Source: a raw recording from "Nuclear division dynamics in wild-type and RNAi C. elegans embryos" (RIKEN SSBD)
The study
A collection of 3D time-lapse DIC recordings of early C. elegans embryos, either wild type (N2) or with one gene silenced by RNAi, made to measure nuclear division dynamics.

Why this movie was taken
It is one recording of many, not chosen for what it shows, and may be uneventful. The embryo was filmed after RNAi of C23G10.8; the record does not say what this gene does or how well it was silenced. Imaging is label-free DIC: there is no fluorescent marker, and grey levels show optical relief, not the amount of any molecule. The six panels are six focal planes of the same embryo, 3.5 µm apart, in reading order, so a nucleus can pass from one panel to the next. Scale 0.158 µm per pixel. Anterior is not marked. There are 177 frames, 40 s apart, from 0 to 117.3 min of recording; time since fertilisation is not recorded. Frames were shrunk and divided by their median brightness, so overall brightness changes over time cannot be read. 136 frames are missing and black, leaving about 41 usable, so events in the gaps cannot be seen or timed exactly.

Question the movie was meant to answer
When and where do nuclei divide in an early embryo after RNAi of C23G10.8, and how does this compare with wild type?

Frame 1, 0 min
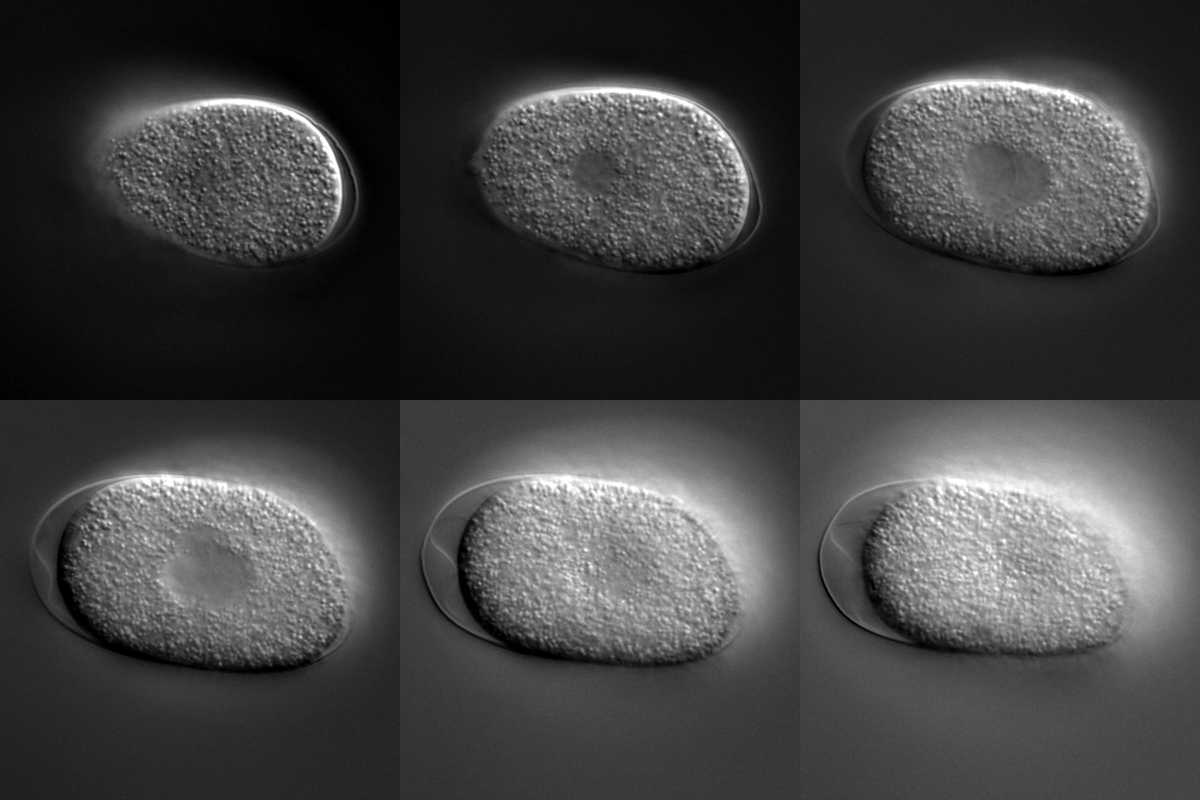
This is a one-cell *C. elegans* embryo, a zygote packed with yolk granules and enclosed by an eggshell. In wild type, the egg and sperm pronuclei meet, move to the cell centre with the sperm-derived centrosomes, and rotate. The nuclear envelopes then break down and a spindle forms along the long axis. PAR polarity and cortical pulling forces draw that spindle toward the posterior, so division yields a larger AB and a smaller P1, which then divide asynchronously. RNAi of C23G10.8 asks whether losing this gene product alters when or where these divisions occur. With its function and the degree of silencing unrecorded, a normal-looking embryo would not prove it dispensable.

The zygote is probably now between pronuclear centration and early mitosis. There is no cleavage furrow, and a single large granule-free zone sits near the cell centre, clearest in the two middle planes. Yolk is excluded there by the nuclei or by the assembling spindle and its microtubules. A faint line within it may be the interface between apposed pronuclei, but no crisp nuclear outline shows, so envelope breakdown may already be underway. The cell is drawn back from one end of the eggshell, leaving a fluid-filled space crossed by a thin membrane; this alone does not identify the anterior.

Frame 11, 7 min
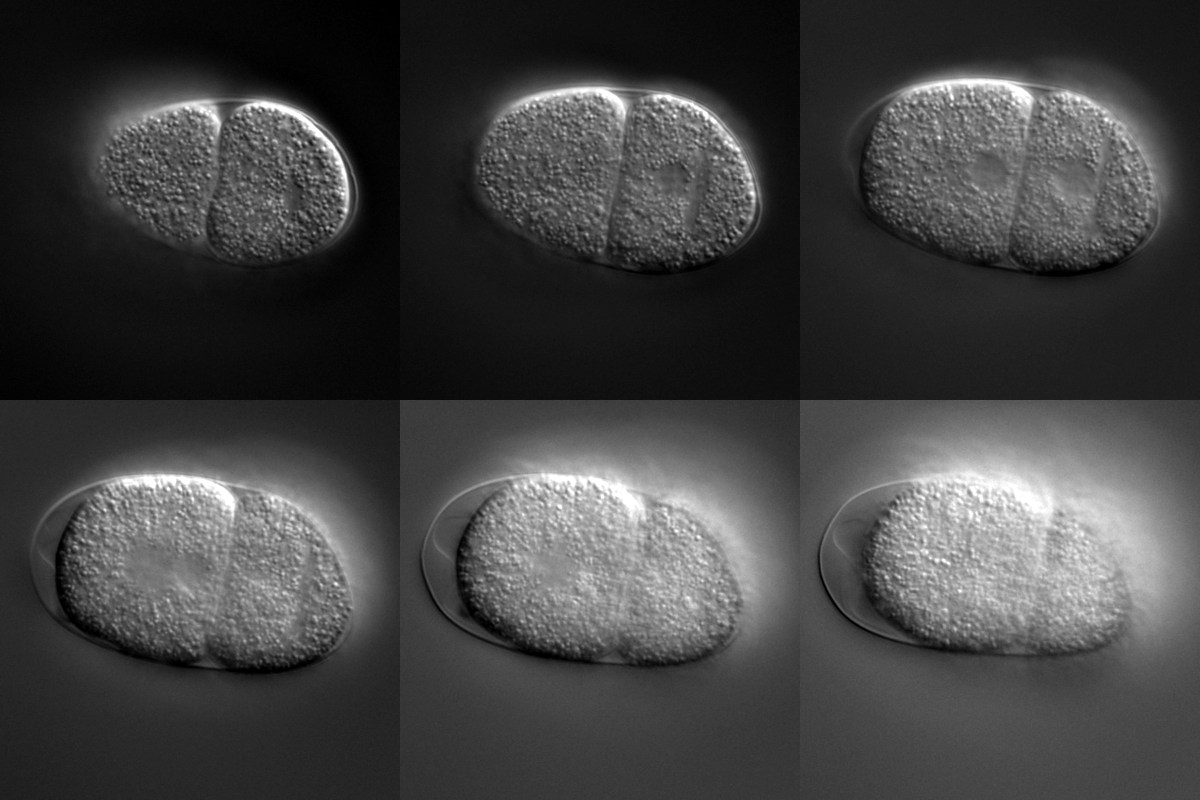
The zygote has completed its first mitosis and cytokinesis, since a membrane now separates two cells through all six planes, each with a small, granule-free nucleus. At 4 min it was in late anaphase: a long granule-free spindle lay along the long axis, ending in a broad clear zone at each pole, and shallow furrows had begun to cut in from both sides. Only spindle assembly and the end of furrow ingression fell in gaps. Seven minutes roughly matches wild type from around envelope breakdown, supporting the earlier guess that mitosis was near.

The division is moderately unequal: the cell beside the fluid-filled space is larger, so it is probably AB, with P1 at the opposite end. The P1 candidate also has a flat, granule-free band on the far side of its nucleus. In wild type, the posterior centrosome region is pulled into such a disc by cortical dynein late in the first division, which strengthens this assignment. The larger cell has a rounder clear area, probably its own centrosome region, in a deeper plane than its nucleus.

The nuclei still lie near the new boundary, as expected soon after telophase. Polarity and spindle pulling thus show no obvious defect here.

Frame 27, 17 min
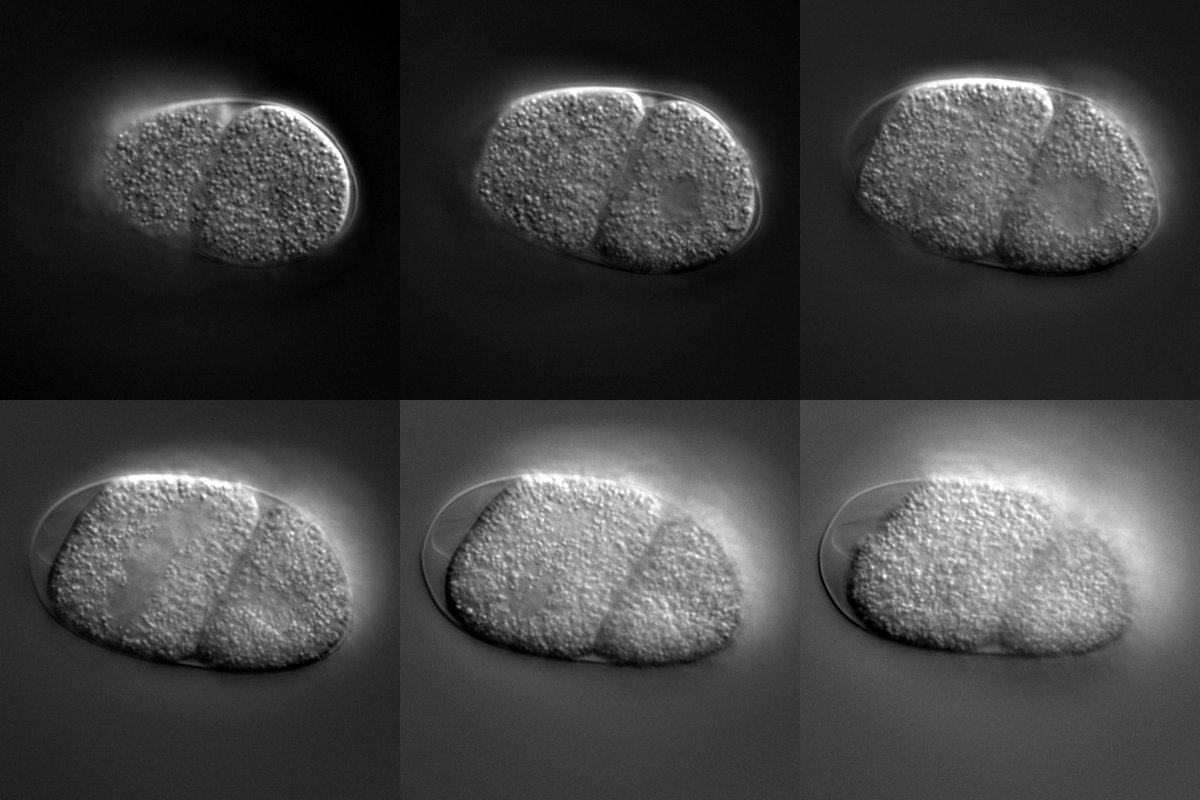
The larger cell has entered mitosis ahead of its sister, which supports calling them AB and P1. AB's round nucleus has given way to an elongated granule-free zone lying obliquely across the embryo, probably a late metaphase or anaphase spindle with yolk excluded at its poles. P1 still has a single, rounder clear area, so it is probably in prophase or near envelope breakdown; its flat disc has dispersed. In wild type, AB leads by about two minutes because it inherits more PLK-1 and cyclin B3, while the DNA replication checkpoint, acting through ATL-1 and CHK-1, delays mitotic entry in P1 (PMC7859328).

The AB–P1 boundary has swung from nearly transverse to clearly oblique, and AB's free side now slants roughly parallel to the spindle. AB's elongating spindle is probably skewing within the confining eggshell, the movement that in wild type begins to set the dorsal–ventral axis. Neither cell has a furrow. About ten minutes from first telophase to this stage shows no obvious delay.

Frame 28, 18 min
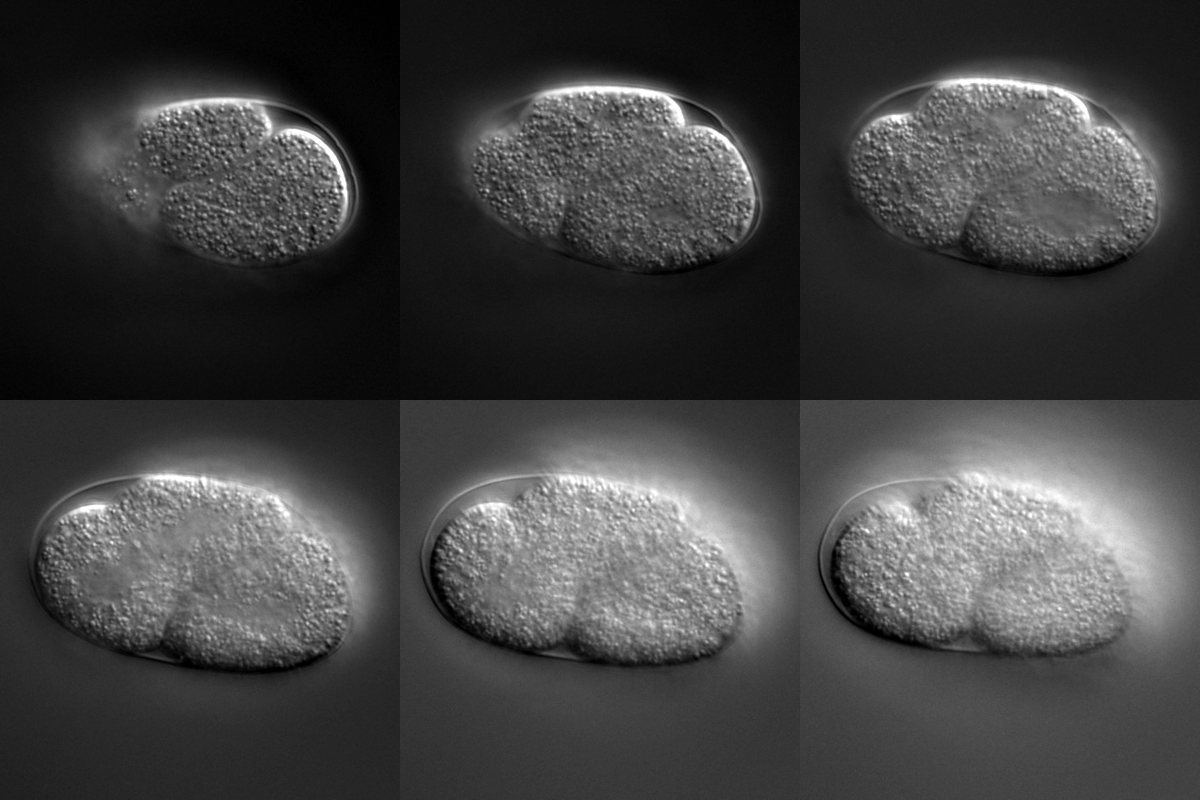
AB has gone through anaphase and is now cleaving. A deep notch cuts into its free side, with a rounded lobe on either side and a granule-free area in each, probably the regions around the separating chromosomes and spindle poles. This supports the earlier late metaphase or anaphase reading. I cannot trace a continuous membrane between the lobes, so cytokinesis may be incomplete. The change took only about a minute, as expected once actomyosin-driven ingression begins.

The spindle's skew has been carried into the daughters' positions: the presumptive ABa bulges into the fluid-filled space, while the presumptive ABp overlies the middle of the embryo beside P1. In wild type, ABp's side becomes dorsal.

P1 has followed into mitosis. Its round clear area has become an elongated zone near the embryo's long axis, probably a metaphase or early anaphase spindle, and P1 has no furrow. The AB-first order and differing spindle orientations match wild type, so this RNAi embryo still shows no obvious defect.

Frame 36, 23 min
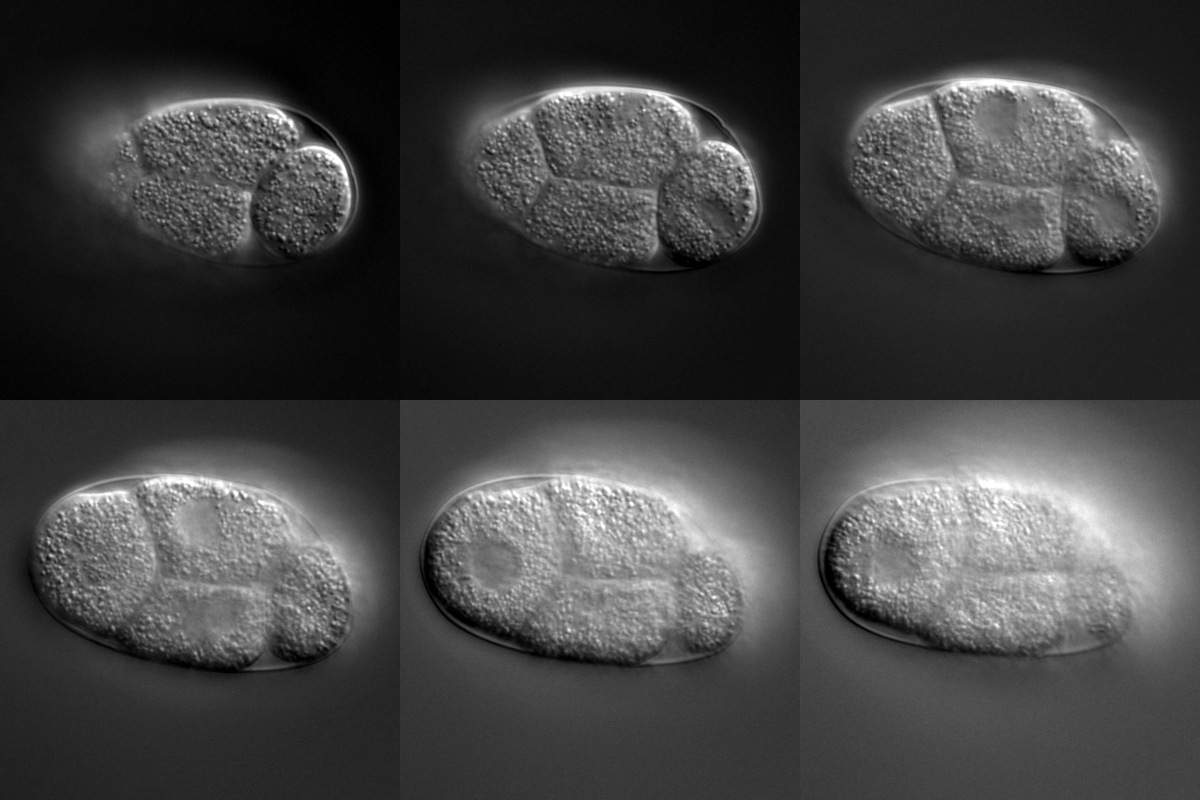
The embryo has reached the four-cell stage: AB's cytokinesis is complete, and P1 has gone through anaphase and divided during the gap. Continuous membranes now separate ABa at the presumed anterior end, ABp above EMS in the middle, and P2 at the posterior. P2 is clearly smaller than EMS, so P1 probably repeated the PAR-dependent, posteriorly displaced division.

ABa and ABp have rebuilt round, granule-free nuclei. EMS and P2 have less regular, elongated clear areas, probably nuclei still re-forming together with their centrosome regions, which fits their later exit from mitosis. ABa's nucleus lies deeper than P2's clear area, probably because the whole embryo tilts through the focal planes.

ABa has rounded out into most of the anterior space, giving the wild-type rhombic packing. P2 touches ABp and EMS but not ABa; in wild type, these contacts deliver Notch signalling to ABp and Wnt signalling to EMS. Cell geometry is therefore suitable, though signalling itself cannot be seen.

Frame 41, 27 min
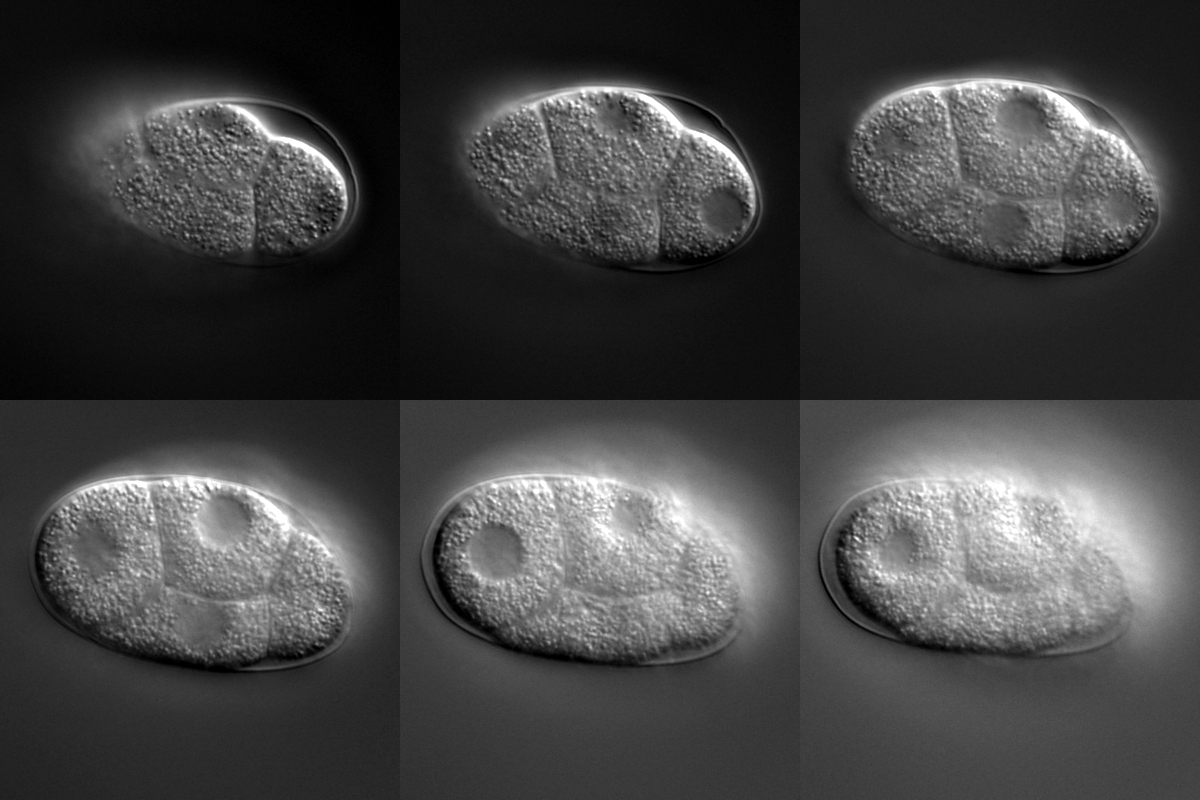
All four cells are now in interphase, and each is enlarging and rounding a nucleus as the re-formed envelope imports protein and excludes yolk. EMS and P2 have exchanged their elongated clear areas for discrete, round nuclei, supporting the earlier reading that they were still finishing mitotic exit. ABa and ABp have especially large nuclei, as expected from their head start. None shows a spindle or furrow. Only about nine minutes have passed since AB cleaved, so this is no sign of delay.

The cells are also spreading against one another. ABp and P2 were rounded, with a deep cleft between them at 25 min; that cleft is now shallower and P2 lies flatter against ABp and EMS. This is probably cortical relaxation after cytokinesis, together with cadherin adhesion, and it broadens the contacts used for P2 signalling.

ABp's nucleus has shifted toward its posterior, outer side, probably moved by centrosomal microtubules or carried with the cell as it changes shape. No division defect is evident.

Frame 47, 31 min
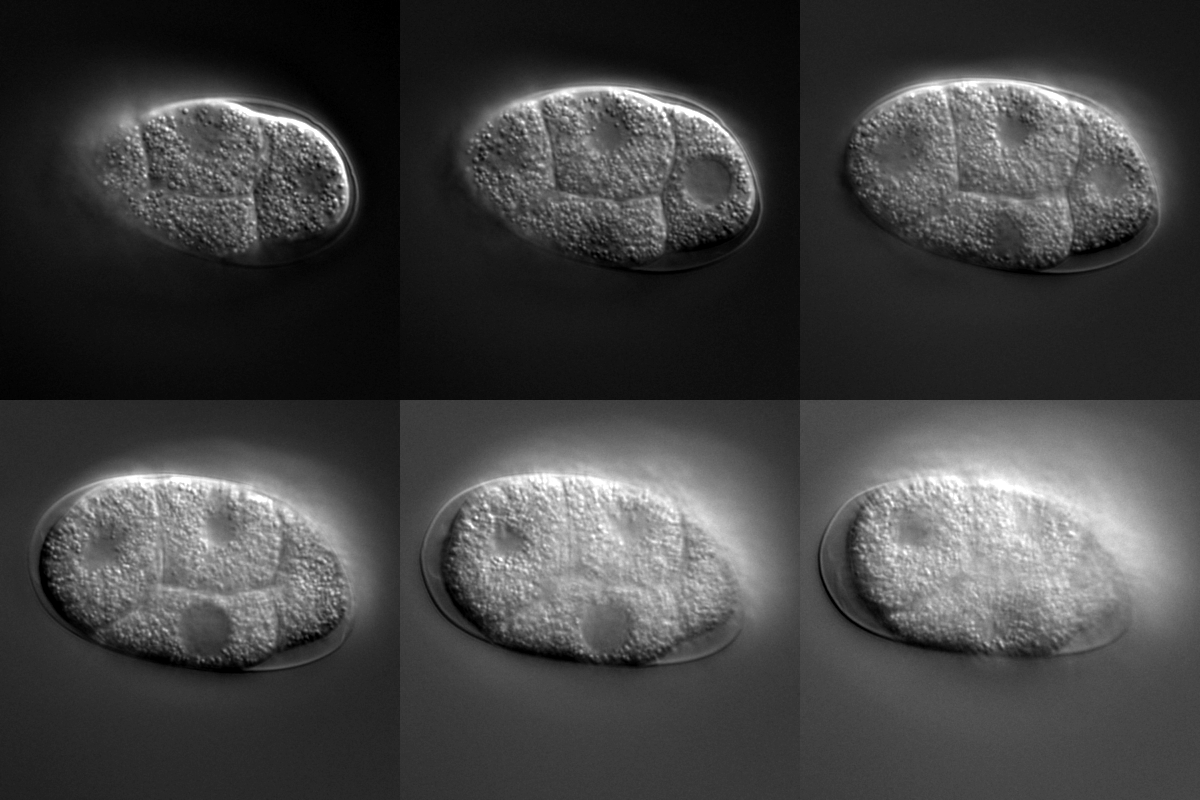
ABa and ABp have entered mitosis together, ahead of EMS and P2. At 28 min both still had large, round nuclei; now each has smaller, irregular granule-free zones that recur through several focal planes, with no crisp envelope outline. The envelopes have probably broken down, with spindles assembling or already formed and lying largely along the viewing depth. In wild type, these cells divide nearly synchronously, and the depth axis in this view would become left–right. Neither has a furrow, and about 13 minutes since AB cleaved shows no clear delay.

EMS and P2 keep large, round nuclei, so they are still in interphase or prophase. EMS's nucleus has moved deeper, while P2's has shifted from the far posterior toward the cell centre, probably through centrosome-linked microtubule forces.

The ABp–P2 cleft has almost closed as P2 fills the space on ABp's side, while gaps have opened beside EMS and in front of ABa. Cortical relaxation and adhesion are probably repacking the cells within the eggshell.

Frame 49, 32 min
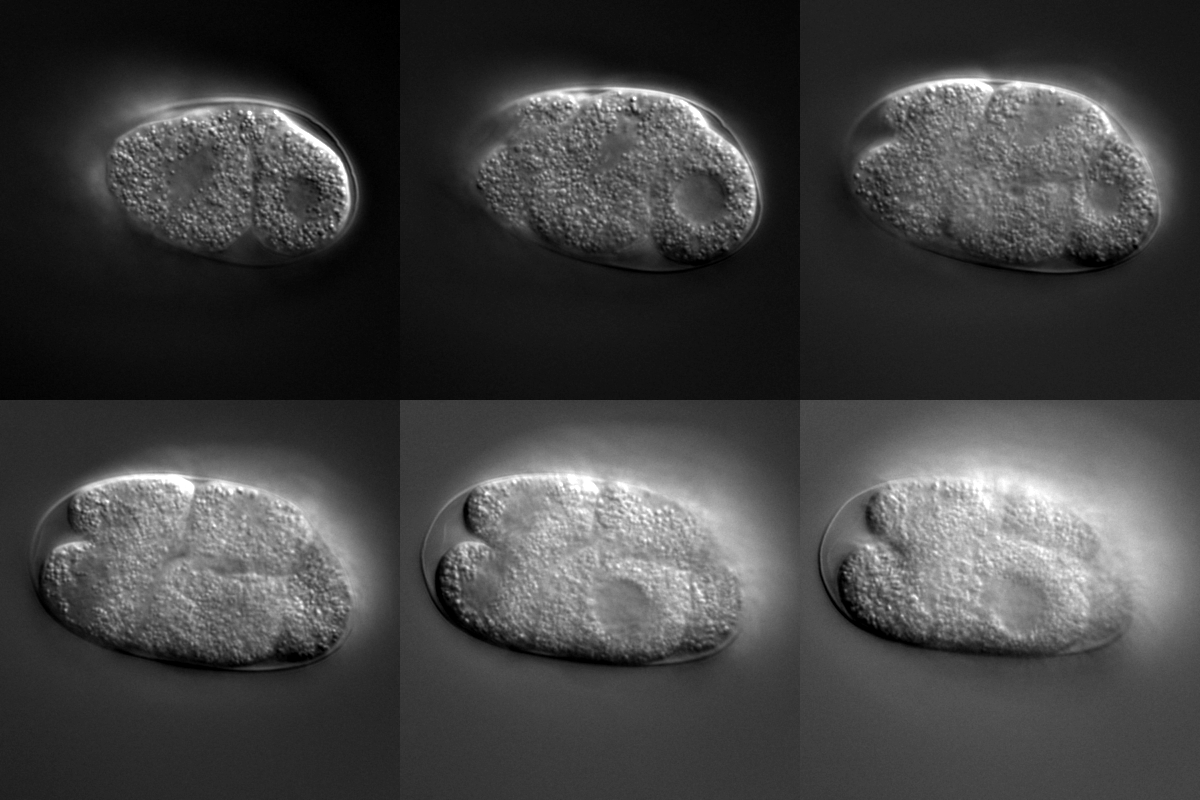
ABa and ABp have moved from mitosis into cleavage within about a minute. A deep furrow cuts ABa's anterior side through the deeper planes, probably driven by an actomyosin ring, but no membrane clearly separates the two lobes, so cytokinesis is probably incomplete. ABp's furrow is not clear, but its division is suggested by a large cell that now fills the shallowest planes and meets P2, where separate ABp and EMS profiles lay before. This is probably one ABp daughter spreading over EMS, whose nucleus now sits in deeper planes.

ABa's in-plane furrow corrects the idea of a spindle lying mainly along the viewing depth: its axis is now probably tilted. In wild type, AB spindles skew as they elongate, and chiral cortical flows shift left daughters forward, breaking left–right symmetry. The offset lobes and shallow bulge are compatible with that, although the true depth direction is unrecorded.

EMS and P2 retain large, round nuclei, so the AB cells still lead as in wild type.

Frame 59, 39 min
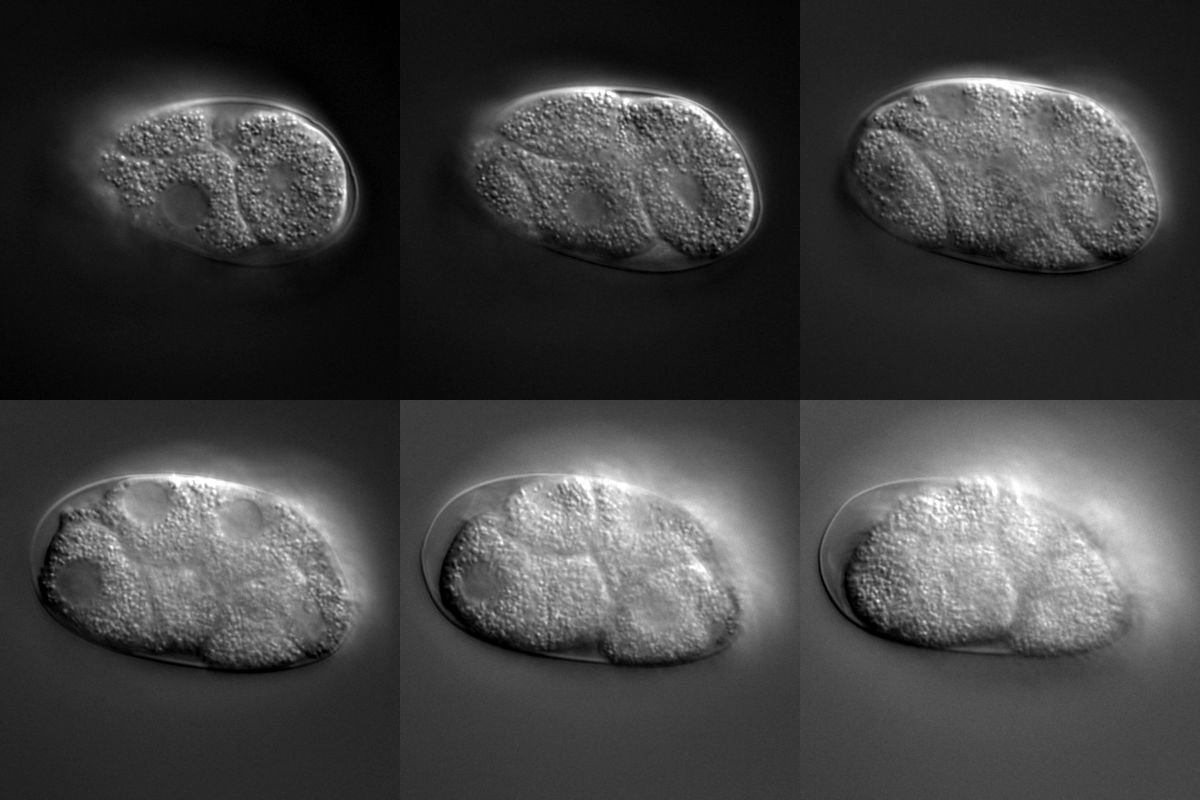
The embryo has probably reached the seven-cell stage: all four AB granddaughters have re-formed nuclei, and EMS has divided during the gap. Round, granule-free nuclei sit in two cells along the presumed dorsal side, one at the anterior end and one in the shallow cell, supporting the earlier inference that ABp was cleaving. ABa's deep furrow has resolved into a boundary between daughters that now press together.

In the deep planes, a new transverse boundary crosses the place where EMS's single nucleus lay, so the cells on either side are probably MS, anterior, and E, beside P2. In wild type, Wnt and Src signals from P2 orient the EMS spindle along this axis and polarise E's endoderm fate. The division direction fits, but fate cannot be seen.

P2's crisp nucleus has become a blurred, somewhat elongated clear zone without a furrow, so it has probably entered mitosis. The wild-type order, AB daughters, then EMS, then P2, therefore appears preserved.

